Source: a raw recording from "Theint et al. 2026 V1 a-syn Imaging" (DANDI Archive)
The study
Lewy body dementias involve alpha-synuclein aggregates in cortical neurons and impaired visual perception. The authors inject primary visual cortex (V1) of Thy1-jRGECO1a mice with alpha-synuclein pre-formed fibrils, which seed aggregates, or a control solution, and image the awake mice through a cranial window over the following months.

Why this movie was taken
It is one of many sessions recording spontaneous or visually evoked activity. Mouse 341, awake and head-fixed, views drifting gratings 2 months after injection; the file does not say which injection. Two-photon imaging, upper layers of V1. jRGECO1a, a red calcium indicator, brightens when neurons and their processes fire; it does not report aggregates. Left: fluorescence. Right: rise above each pixel's 30th percentile in the clip (black 0%, white +74%), same field; faint flickering grain is photon noise. By protocol, gratings in one of 8 directions last 1 s, with 3 s gray between; onsets and directions are not in the file. Excerpt: raw frames 461-1060 of 1500 at 10 Hz, 4 averaged per frame (0.4 s), 59.6 s. Pixel size given as 1.1 µm. Frames were rigidly aligned; motion in depth remains. Not chosen for its content; may be uneventful.

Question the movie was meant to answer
Which cells or processes change in fluorescence while gratings are shown, when, and how often?

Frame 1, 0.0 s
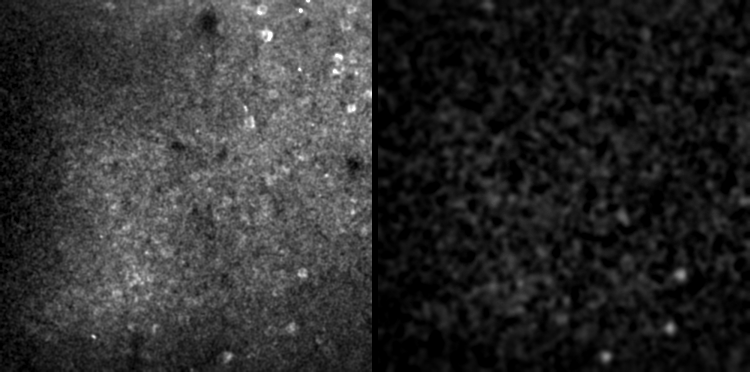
These are upper-layer neurons of V1 in an awake mouse, mostly excitatory cells because the Thy1 promoter drives jRGECO1a chiefly in pyramidal neurons [PMC6181368]. Their cell bodies sit in a haze of dendrites and axons, and the dark gaps are probably blood vessels in cross-section. When such a neuron spikes, voltage-gated channels admit calcium, the indicator binds it and brightens, and the signal fades as calcium is pumped out. The fade is quick: in other Thy1-jRGECO1a mice V1 somata lost half their signal within 0.11 to 0.18 s after a grating response [PMC6181368], and virally labelled ones within about 0.4 s [PMC4846379]. In mouse V1, many neurons prefer certain grating directions, while running and arousal also change their firing. The recording asks which cells fire during gratings and how often; it cannot show aggregates, or by itself reveal any effect of the injection.

At the start, most of the local network is quiet, with activity confined to a few neurons. Three separate cell bodies near one edge of the field are above their own baselines, and a fainter rise lies nearby, perhaps another soma or process. Several appear as rings in raw fluorescence, as expected when the indicator is kept out of the nucleus. The brightest cells and puncta, clustered in the opposite corner, show almost no rise, so their brightness probably reflects strong expression, high resting calcium or indicator accumulated in lysosomes. Whether a grating is on is unknown.

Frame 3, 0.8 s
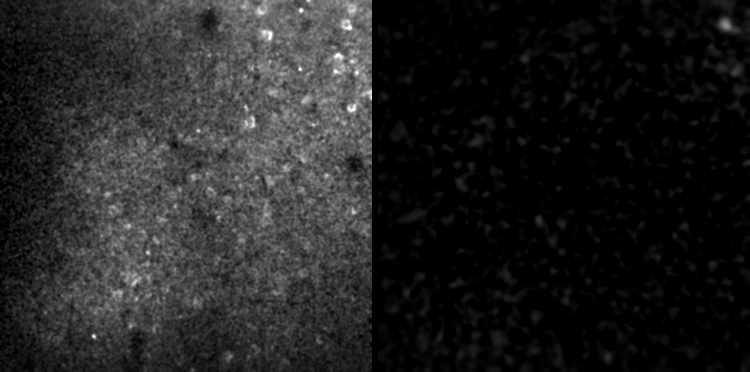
The early activity is ending and a different neuron is becoming active. Of the three raised cell bodies, two fall to a weak remnant or baseline within 0.4 s, while the third stays high for that frame and drops by 0.8 s. The staggered declines fit separate bursts that ended at different times. They are steep, but jRGECO1a in Thy1 mice halves in well under 0.2 s [PMC6181368], so one 0.4 s step can remove most of a transient without any change of focus. The strongly labelled cells keep their outlines meanwhile, so no large shift in depth is evident.

By 0.8 s a ring-shaped soma in the bright cluster at the opposite corner rises above its baseline, with a fainter rise near it. This is probably new spiking, so at least one strongly labelled cell there can apparently still respond.

The haze between cells also dims across the field, by about 7%. Falling activity in many dendrites and axons would do this, although a small movement could add to it. No broad grating response is evident.

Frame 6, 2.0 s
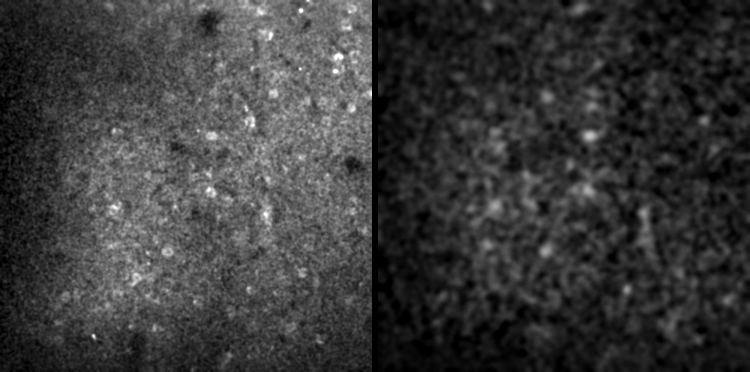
The local network shifts from near silence to a broad increase in calcium signal between 1.2 and 1.6 s. At 1.2 s only two separate somata rise, both largely gone a frame later. By 1.6 s several midfield somata and an elongated structure, perhaps a dendrite with its soma, stand out above brighter neuropil, and mean fluorescence is about 11% above its level just before. One soma then fades while another stays high, and new ones emerge by 2.0 s. Such staggering fits neurons firing at different times, with the haze reporting shared activity in their processes. A grating could drive this, as could running or arousal.

Depth motion is a poor explanation for most of it. The strongly labelled cells in the opposite corner keep their outlines and average contrast while the neuropil rises, and the rise is about three times larger, relative to resting signal, in midfield neuropil than in that brighter corner. A focus change would not spare the sharpest structures in the field.

The corner-cell rise seen at 0.8 s had vanished by 1.2 s, as a short burst cleared at jRGECO1a's usual speed would.

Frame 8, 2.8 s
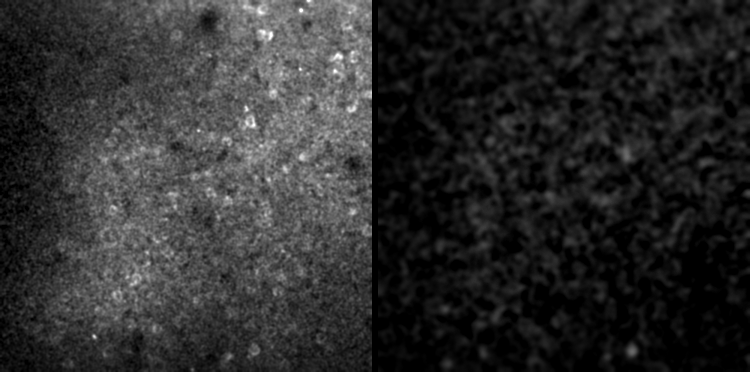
The broad rise is subsiding, in a staggered way that calcium clearance after brief bursts explains. One midfield soma drops out by 2.4 s, while two others, including a clear ring, stay up and the elongated process weakens. By 2.8 s the somata are near baseline, and the mean rise of the haze has fallen to about half its 2.0 s peak. One of the two persistent somata still shows a faint ring at rest, so it has dimmed in place. The other, lower one is lost in the haze; a weakly labelled cell can do this when its calcium falls, since only a raised signal lifts it above the surrounding processes.

A shift in depth is not needed, because the strongly labelled cells change little between 2.0 and 2.8 s. The whole rise has lasted a little over a second, about what a 1 s grating would be expected to evoke, but one rise cannot show that a grating caused it.

A soma near the far edge is weakly raised at 2.8 s and may be starting to fire.

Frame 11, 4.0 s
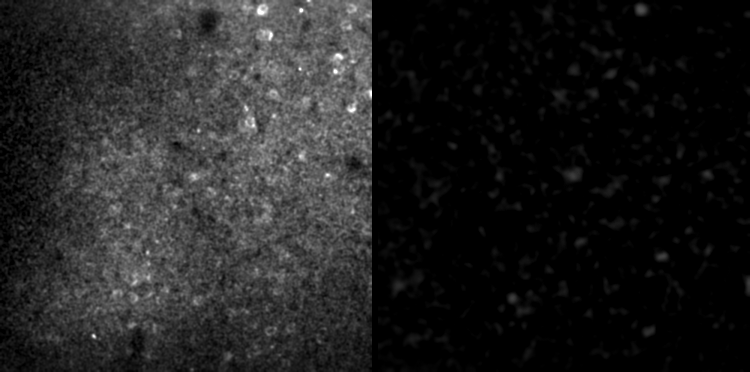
The local network shows sparse, scattered activity, with no shared response that would suggest many cells following one grating. At 3.2 s a compact midfield structure, a fainter neighbour and a soma beside the strongly labelled cluster rise together. The first two are gone by 3.6 s, which a short burst allows given how fast this indicator clears. The soma near the cluster is a firm firing candidate: its ring stays raised through 3.6 s, then sinks into the background at 4.0 s.

Another small soma peaks at 3.6 s and leaves at most a weak remnant at 4.0 s, which fits a brief burst followed by calcium clearance. The far-edge soma from 2.8 s likewise fades over several frames, making some firing there more plausible.

By 4.0 s the neuropil has dimmed almost everywhere, completing a decline that began at 2.4 s. The strongly labelled cells stay in focus, so the dimming probably reflects less activity in local dendrites and axons.

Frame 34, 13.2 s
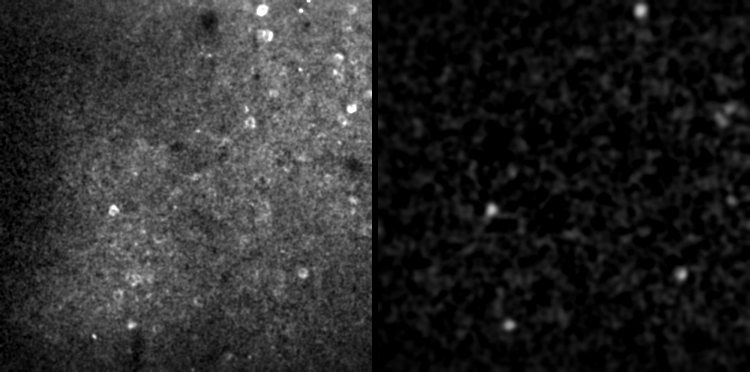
The neuropil now brightens on a regular beat, and a few V1 neurons fire repeatedly around it. Haze rises start at 5.6 and 9.6 s, each 4 s after the last, counting from 1.6 s. That is the grating cycle, so visual drive to many dendrites and axons is likely; in other mouse V1, neuropil follows gratings more reliably than somata do [PMC5519560]. The 9.6 s rise brings up several midfield somata by 10.0 to 10.4 s, which fade over the next frames as bursts would.

Other firing falls off the beat. A midfield soma begins to brighten at 4.0 s in a dark patch, peaks at 4.8 s and fades in place by 5.6 s, a clean transient before the next haze rise. Another soma, at mid-height near the dim margin, brightens sharply at 11.2 s, fades to near baseline by 12.4 s, then climbs again at 13.2 s. Two bursts are likely. They lie 2 s apart, so they cannot both be responses to grating onsets; one might be spontaneous or linked to running.

By 13.2 s, separate somata are raised against low neuropil, including a strongly labelled cell at the field edge.

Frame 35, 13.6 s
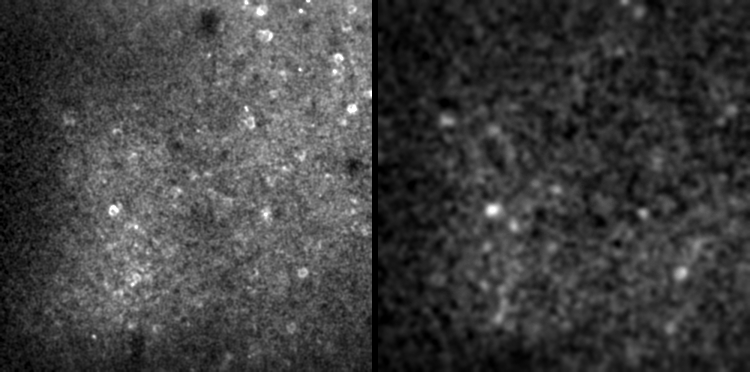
The local network gives another field-wide calcium rise, exactly on the 4 s beat of the earlier ones, so a grating has probably just appeared. Neuropil brightens by about 12% within 0.4 s, most strongly in midfield, as shared visual input to dendrites and axons would produce. Depth motion is a weaker explanation: the strongly labelled cells keep their structure, and their corner brightens only about half as much as midfield.

The soma low in the field and the strongly labelled cell at the field edge lose much of their rise as the haze comes up. Both drops are within jRGECO1a's clearance speed, so brief spiking at 13.2 s remains likely in each. Cells can therefore be falling silent just as the shared input arrives.

The dim-margin neuron climbs further as a sharp ring, as calcium would while still accumulating during a burst. Its rise began a frame before the haze, so the grating may have prolonged its firing rather than started it. Another ring low in the field also climbs. A thin process, barely visible at 13.2 s, brightens too; it is perhaps a dendrite, but its parent cell cannot be identified.

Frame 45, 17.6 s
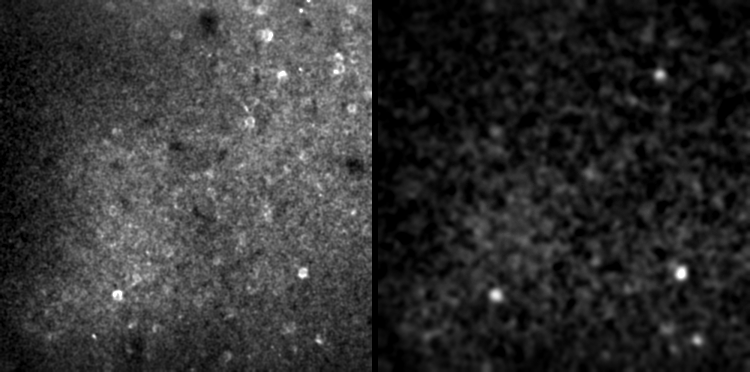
A field-wide response ends, the patch falls quiet for over a second, and then a few V1 neurons fire before the next haze rise. The neuropil and several somata stay up through 14.4 s, then drop by 14.8 s, about 1.2 s after onset, which suits a 1 s grating followed by rapid clearance. The dim-margin ring fades over the same frames and is lost in the haze at 14.8 s, then returns as a dim ring by 16.4 s.

The near-uniform darkness at 14.8 and 15.6 s probably reflects low activity, since the strongly labelled cells remain well focused.

One neuron low in the field, raised at 13.6 s, rests as a faint ring at 16.4 s, brightens sharply by 16.8 s, dips at 17.2 s and peaks again at 17.6 s. Another, also visible at rest, rises between 16.8 and 17.6 s. A soma near the field margin is high at 16.8 and 17.2 s and largely gone by 17.6 s, as a short burst would be. These begin 3 s or more after the last haze rise, so they are probably spontaneous or running-related. At 17.6 s a weaker haze rise returns, again on the 4 s beat.

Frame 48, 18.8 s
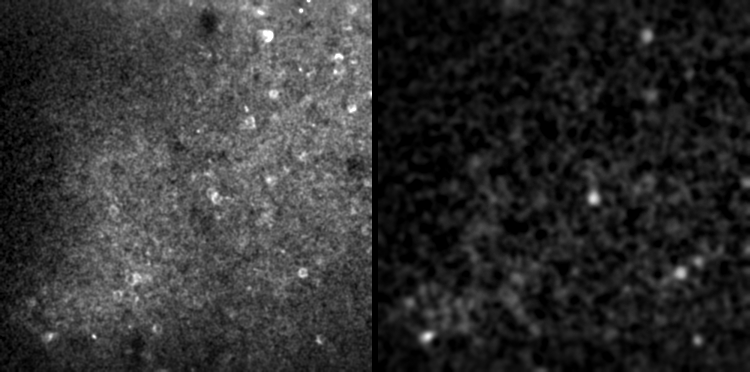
Firing in this patch of V1 passes between a few neurons at different times while the haze stays modestly raised, from 17.6 through 18.8 s. This shared rise is weak, about 6%, but it falls on the 4 s beat, so it may be a response to a grating that suits few of these cells. Of the two strongly raised somata low in the field, one dims over 0.8 s while its ring stays visible, which fits calcium clearance after a burst. The other falls sharply by 18.0 s, sinks to near baseline at 18.4 s and is raised again at 18.8 s. Both steps fit jRGECO1a kinetics, so it has probably fired a new burst.

Two small somata near the lower margin are further firing candidates. One rises through 18.0 to 18.4 s and then weakens; the other appears at 18.0 s and stays high. By 18.8 s a midfield soma brightens abruptly; it was raised at 2.0 and 6.4 s, so it is a neuron that recurs rather than one newly brought into focus. A strongly labelled cell already in view also rises modestly, so brief spiking is plausible there. This staggering means somata do not share one onset.

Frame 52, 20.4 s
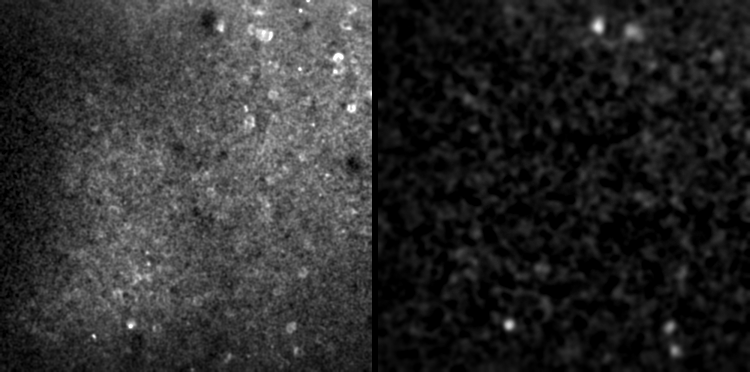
A few V1 neurons fire at separate times, then the patch goes nearly quiet before a different set rises. The clearest burst is in a ring low in the field: already raised at 18.8 s, it peaks at 19.2 s, then drops to a weak remnant through 20.0 s. Its ring stays visible at rest, so calcium entry and clearance explain this well. The midfield soma from 18.8 s holds through 19.2 s and fades at 19.6 s, as a burst would. The soma in the lower corner loses most of its rise within 0.4 s, a drop this fast indicator allows.

A compact soma or process near the lower margin climbs steadily from 19.6 to 20.4 s, as calcium would during continued firing. At 20.4 s a cell beside a probable vessel, tissue next to a strongly labelled cell and two lower rings rise abruptly. The neuropil is low at that moment and the next 4 s beat is still more than a second off, so these are probably spontaneous firing or input tied to arousal rather than a grating onset.

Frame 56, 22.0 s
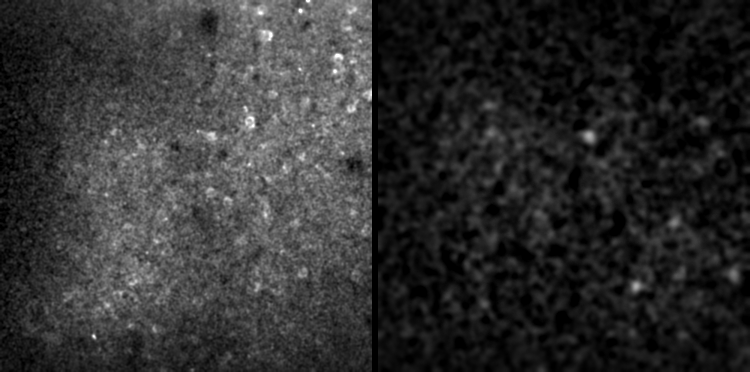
The patch passes through a brief lull, and then a modest haze rise at 21.6 s, on the 4 s beat, brings up a different set of neurons. By 20.8 s most of the 20.4 s rises have collapsed together, which this fast indicator allows if their bursts were short. The compact structure near the lower margin, which had climbed for 0.8 s, falls with them. Two somata on one side of midfield stand out at 21.2 s and have faded by 21.6 s.

The best spiking candidate is a midfield soma with a thin process, perhaps a dendrite: it rises at 21.6 s and holds through 22.0 s while the surrounding haze weakens. It was also raised at 1.6 s. Two others that rise now, one beside the strongly labelled cluster and one near the field edge, were last up together at about 6.4 s, in the haze rise 16 s earlier. If the gratings step through their 8 directions in a fixed order, 16 s would return the same orientation drifting the opposite way, so these cells may share an orientation preference. A lower soma also climbs across these frames.

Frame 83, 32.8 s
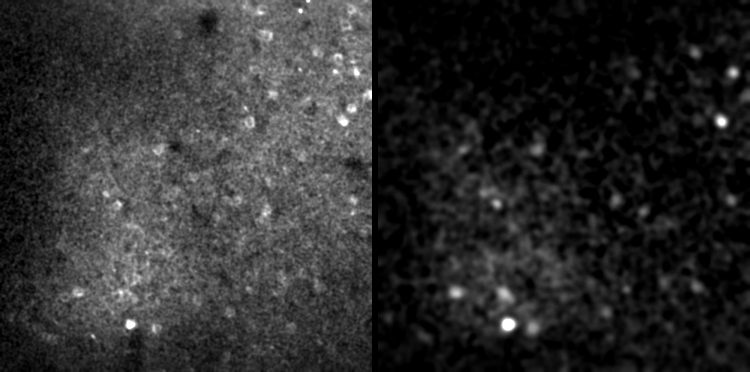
The network gives two of its strongest shared responses so far, at 25.6 and 29.6 s, on the 4 s beat. Mean fluorescence rises about 14% and 17%, and more than a dozen somata and processes stand out, as expected when a grating drives many cells. Two midfield and lower-margin somata that respond at 25.6 s also did at 9.6 to 10.0 s, 16 s before, again suggesting orientation preference. After 26.4 s everything drops within 0.4 s.

Not all firing waits for the beat. The midfield soma from 21.6 s peaks at 22.4 s, after its haze has faded. Another begins to rise at 28.8 s in a nearly silent patch, is strong at 29.2 s and weakens in place after 29.6 s, so the shared rise cannot have caused its onset.

From 30.4 to 32.8 s many cells keep firing, with a second haze rise at 31.6 s, 2 s after the last. One midfield soma weakens at 30.8 s and returns at 31.2 s; a soma low in the field peaks at 31.2 s and halves with each frame, as clearance predicts. By 32.8 s a lower-margin soma has climbed to a strong rise. Such prolonged, off-beat recruitment would suit running or arousal, and accompanying movement probably adds to it.

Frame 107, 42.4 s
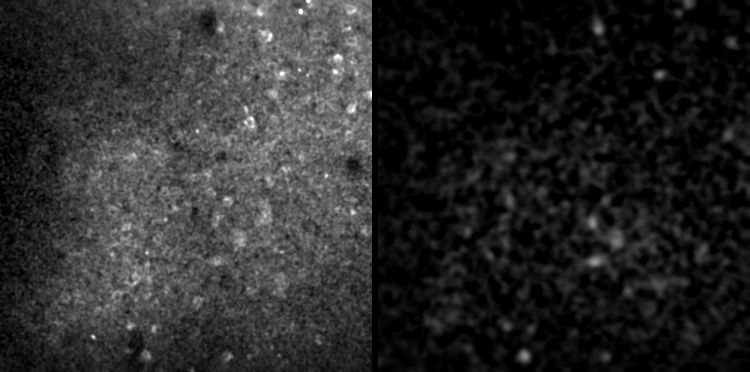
This patch of V1 gives its widest recruitment so far at 33.6 to 34.4 s, then falls nearly silent. On the 4 s beat, haze rises about 17% and some two dozen somata and processes are raised at 34.0 s, several of them sharp midfield rings. A grating combined with raised arousal could do this. The response collapses by 34.8 s, leaving a few fading rings. One midfield soma active here was also active at 1.6 s, 32 s earlier, the time a fixed sequence of 8 directions would take to repeat.

A lower-corner soma fires again at 36.4 s in a dark field, so some firing is off the beat. The next rise, at 37.6 s, is weaker and brings up a midfield soma and a cell near the field edge, both active at about 6 s, again 32 s earlier. Near silence follows at 38.8 s.

The clearest single transient is a midfield soma that climbs from 39.6 s, peaks at 40.0 s and is almost at baseline by 40.8 s. It rises again at 41.6 s, now with the haze, so the second burst may be grating-driven and the first not. A soma low in the field, raised at 33.6 to 34.4 s, peaks again at 40.4 s, so it probably fired more than once.

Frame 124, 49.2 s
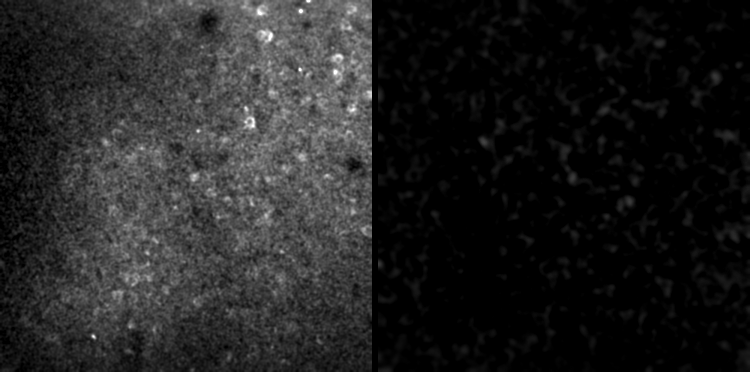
A few V1 neurons fire briefly around one modest shared rise, then the patch falls almost quiet. At 44.0 to 44.4 s the dim-margin neuron and a strongly labelled edge cell are raised against low neuropil, so both probably spike without a grating onset. At 45.6 s haze rises on the 4 s beat, and three lower somata rise with it and lose their signal by 46.4 s or so. One of them was also up at about 14 and 30 s, 16 s apart each time, so a shared visual input that suits its orientation is the likelier cause.

The best single burst is a soma low in the field: weakly raised at 46.4 s, it brightens strongly by 46.8 s and falls to a faint remnant at 47.2 s, with a dim ring in the same place at 48.0 s. A smaller midfield transient starts at 46.8 s, is clearest at 47.2 s and fades in place through 47.6 s; it outlasts the 46.8 s neuropil rise, which favours spiking. Two strongly labelled cells rise at 46.4 s and may also have fired.

By 49.2 s no soma rises convincingly. The neuropil is dark while the strongly labelled cells are sharply focused, so the network is probably quiet.

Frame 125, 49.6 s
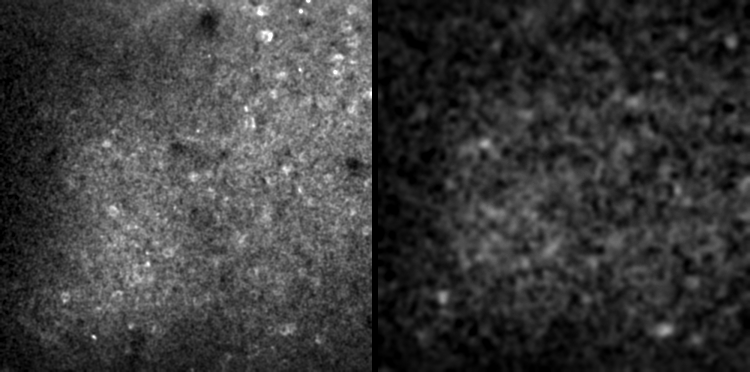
The neuropil signal returns across most of the patch within 0.4 s, on the 4 s beat, so a grating has probably just recruited shared input to many dendrites and axons. The rise is about 12% overall, 13% in midfield neuropil but only 5 to 7% in the strongly labelled corner and the dim margin. Screen light leaking into the detector would add a similar amount everywhere, so it cannot be the main cause. A shift in depth is also unlikely to be: one strongly labelled ring looks less complete than at 49.2 s, but its neighbours and the small bright puncta keep their outlines.

Few somata join in at first. Two near the lower margin stand out above the haze and may have spiked, although neither was clearly visible at rest at 49.2 s. A small midfield soma, already weakly raised, brightens in place, but only about as much as its surroundings. Processes that respond before many local somata would fit input arriving from cells outside this field or plane.

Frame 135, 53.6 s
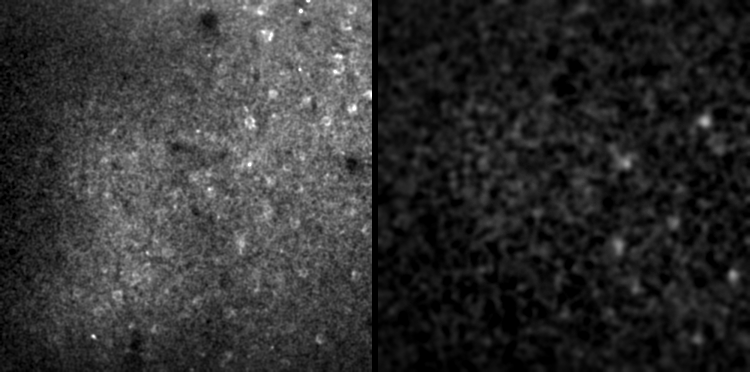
A shared response ends, a few V1 neurons fire separately, and the next haze rise arrives on the beat. The two somata near the lower margin lose their rise by 50.4 s as the neuropil dims, as both would when a short drive ends. The small midfield soma fades more gradually in place. Other lower cells, raised at 50.0 to 50.4 s, are almost all back to baseline by 50.8 s; these drops lie within jRGECO1a's speed.

The best isolated burst is in another soma near the lower margin: faintly visible at rest at 50.8 s, it is bright by 51.6 s, then weakens in place through 52.8 s against low neuropil. A midfield soma rises with it and also fades. Both start about 2 s after the last haze rise, so they do not follow a grating onset and may share some other input, or a delayed one. A strongly labelled ring also rises at 51.6 s and is still in view after losing its rise, so brief spiking is possible.

At 53.6 s the haze returns, with a cell beside the strongly labelled cluster and one near the field edge. Both rose together at 21.6 s, 32 s earlier, so the same grating direction has probably come round again.

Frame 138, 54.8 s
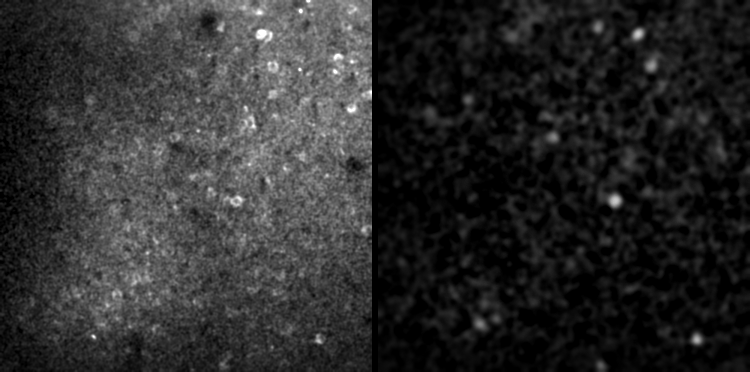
A modest shared response fades in this patch of V1, and the somata raised at 53.6 s give way to others. The cell near the strongly labelled cluster holds its rise through 54.0 s, weakens in place at 54.4 s and is gone by 54.8 s. Calcium clearance would give that course, so spiking there at 53.6 s is now more plausible. Two midfield somata weaken at 54.0 s and are largely lost by 54.4 s, also as clearance would predict.

A soma near the lower margin is the best new candidate. Its resting ring, weakly raised at 53.6 and 54.4 s, brightens in place at 54.8 s. A midfield ring shows the strongest rise at 54.8 s; it was not clearly visible before, but a weakly labelled neuron can emerge from the haze only when it fires. Nearby, a strongly labelled cell and two neighbours rise at the same moment while the neuropil dims. Their shared timing could reflect common input, although a small movement cannot be excluded. These late rises start about 1.2 s after the haze did, so they may be delayed responses, responses to grating offset, or spontaneous.

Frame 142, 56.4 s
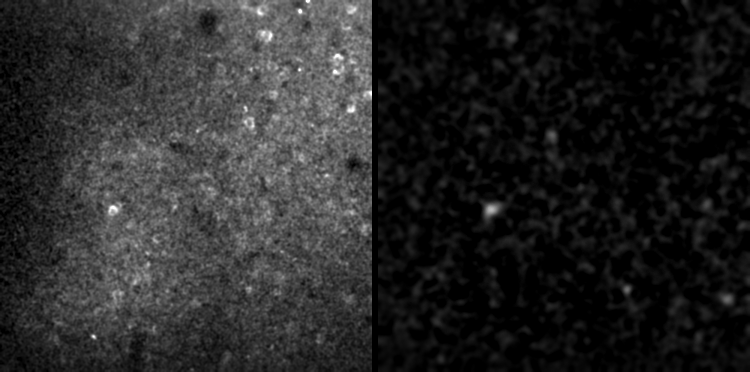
One V1 neuron gives a clean calcium transient as the rest of the patch falls almost quiet. This soma, at mid-height near the dimmer margin of the field, is a faint ring at 55.2 and 55.6 s with little rise, brightens sharply in place at 56.0 s and is slightly weaker at 56.4 s. Its ring was already in focus and the surrounding neuropil is low, so calcium entry during a short burst explains this better than motion. A compact spot beside it, perhaps a process or another cell, rises weakly at 55.6 s, just before the burst.

The midfield ring that was strongest at 54.8 s is lost by 55.2 s, fast even for this indicator, so either its burst was very brief or a slight movement helped remove it. The soma near the lower margin keeps a dim ring and a weak remnant at 55.2 s, which supports brief spiking.

The burst starts 2.4 s after the last haze rise, probably during gray screen. With one strong responder, spontaneous firing is likelier than a shared grating response.

